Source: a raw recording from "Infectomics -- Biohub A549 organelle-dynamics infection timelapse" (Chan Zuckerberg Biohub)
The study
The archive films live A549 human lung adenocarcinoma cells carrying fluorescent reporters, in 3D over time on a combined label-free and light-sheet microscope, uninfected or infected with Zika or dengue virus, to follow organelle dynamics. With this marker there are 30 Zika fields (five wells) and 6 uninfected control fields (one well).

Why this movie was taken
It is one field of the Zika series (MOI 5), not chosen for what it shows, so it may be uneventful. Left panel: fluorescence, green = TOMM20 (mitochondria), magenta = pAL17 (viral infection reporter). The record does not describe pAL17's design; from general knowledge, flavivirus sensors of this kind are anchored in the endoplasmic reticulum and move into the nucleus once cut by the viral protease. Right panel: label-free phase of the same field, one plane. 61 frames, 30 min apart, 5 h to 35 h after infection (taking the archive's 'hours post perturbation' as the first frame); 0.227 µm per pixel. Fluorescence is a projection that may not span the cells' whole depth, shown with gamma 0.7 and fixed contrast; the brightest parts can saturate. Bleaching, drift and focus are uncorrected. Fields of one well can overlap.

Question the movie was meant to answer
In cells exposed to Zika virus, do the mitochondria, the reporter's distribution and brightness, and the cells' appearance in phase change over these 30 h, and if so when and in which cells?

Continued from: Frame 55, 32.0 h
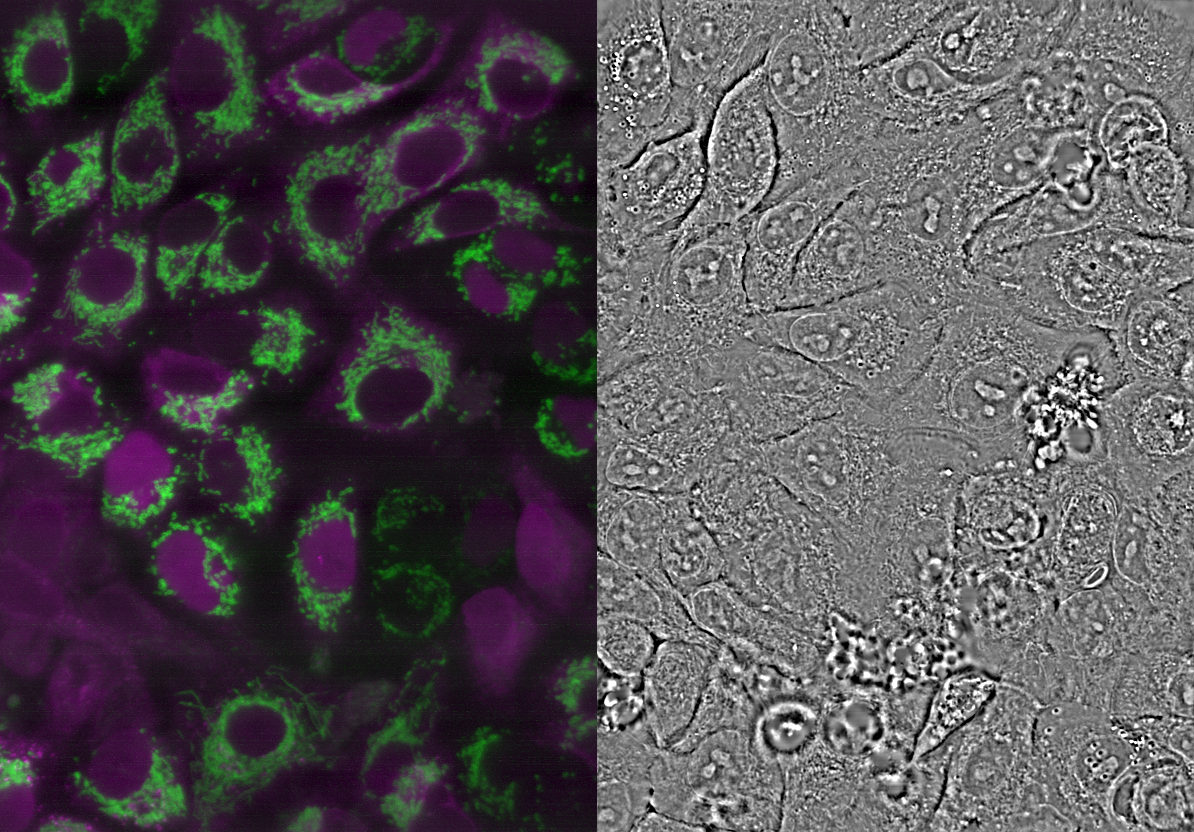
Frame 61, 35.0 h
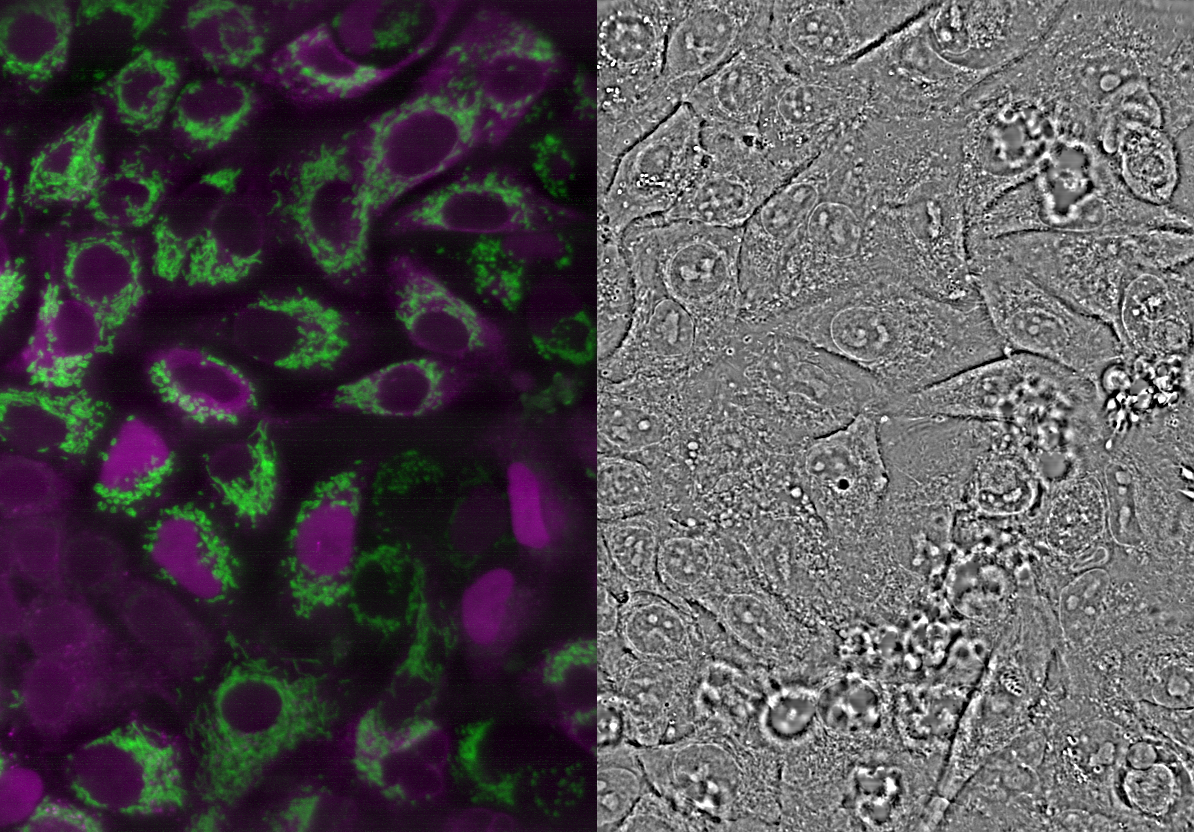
Infected-looking and cycling cells both remain at 35 h, and some lineages pass from one state to the other. In the strongly nuclear-pAL17 cells at left-centre, mitochondria lie mostly as short pieces and round dots at 33.5–35.0 h, while most reporter-dim neighbours keep threaded crescents. One of these cells already had short mitochondria when its nuclear signal was only starting to rise, so which comes first is unsettled; excess fission or swelling of stressed mitochondria could explain the fragments. A neighbouring nucleus that brightens as it elongates belongs to a daughter of the 30.0 h division, and the two TOMM20-poor cells at right that concentrate reporter into compact nuclei are the sisters born at 28.0 h. Cells can therefore show sensor cleavage within hours of completing mitosis, though shrinkage perhaps adds to the signal.

A right-edge cell with moderate nuclear reporter collapses into blebs between 33.0 and 33.5 h, probably another Zika-driven death. Of the abutting nuclei above it, the compressed one dwindles and is lost by 35.0 h while the other stays faint, with sparse mitochondria around them; leakage or a focus change could explain this.

Three reporter-dim cells complete division. The large central one, still flat at 33.5 h, is contracted with dispersed TOMM20 around a bar of chromosomes at 34.0 h, and two cells by 34.5 h. Infection thus remains asynchronous, without sheet-wide mitochondrial collapse.

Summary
Zika probably infects this A549 sheet asynchronously, so infected-looking and cycling cells share it. TOMM20 shows mitochondria that rearrange in interphase, scatter as short pieces during mitosis and re-form around daughter nuclei within about 30 minutes; many cells divide this way from 5 h to 34.5 h. From about 11.5 h, pAL17 rises in the nuclei of a lower cluster and a few side-edge cells, as expected if NS2B-NS3 frees an ER-anchored sensor; dimmer cluster nuclei join between 14 and 20 h. From about 18.5 h these cells contract, gaps open around them, and by 20 h some nuclei are indented by a round zone that mitochondria encircle. Between 21.0 and 21.5 h three reporter-positive cells bleb and lose reporter and mitochondria. Two more follow at 26.5 h, five or more between 29 and 31.5 h and another at 33.5 h, probably by apoptosis and then lysis. Formerly dim central cells turn on nuclear pAL17 from about 25 to 27.5 h, and mitochondria break into short pieces and dots in some of them, one already by 27 h. Most upper cells stay reporter-dim, spread and threaded.

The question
Largely yes, in some cells. Nuclear pAL17 rises in the lower cluster (about 1.6-fold in the brightest nucleus by 12 h) and later at left-centre and right, although reporter fades over the field as a whole. In two uninfected control fields reporter fades too; two tracked control nuclei lost well over half their signal by 18 h, so exposure alone does not explain the rise. Refractile gaps and debris build up from 18.5 h here and in a second Zika field but not in those controls. Mitochondria remain largely threaded for hours after the shift; fragmentation is limited to some bright or brightening cells, and late control networks can look short as well, so it is the weakest of the three changes. Attribution of each cell to Zika is not settled: there is no viral stain, many nuclei already held reporter at 5 h, as in controls, and bleaching, focus and uneven expression affect brightness.

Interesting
First, dividing cells are reporter-dim, and no strongly nuclear-pAL17 cell was seen to divide; yet daughters of the 24 h, 28 h and 30 h divisions became nuclear-positive within hours. Zika has been reported to arrest cells in S phase, though a few infected cells still divide normally (PMC8699624), so these mothers may have been at an early stage or not yet infected. Confidence is moderate for the pattern and low for the cause; a FUCCI cell-cycle reporter and endpoint NS3 staining would test it.

Second, some bright nuclei are indented beside a round zone encircled by mitochondria (from about 20 h), and one lies beside a granular zone (28 to 32 h). In A549 cells Zika replication vesicles gather on one side of the nucleus in about 80% of infected cells by 24 h (PMC13288479), so these could be replication compartments displacing organelles. Confidence is moderate for the shape and low for its identity; staining for dsRNA and NS3, or correlative electron microscopy, would decide.

Third, nuclear pAL17 begins at different times in different cells, from about 11 h to after 30 h, and the interval before death varies from about six hours to well over ten. Late cells may be secondary infections or slow primary ones. Confidence is low; neutralising antibody added after entry should block the former, while a caspase reporter would time death.

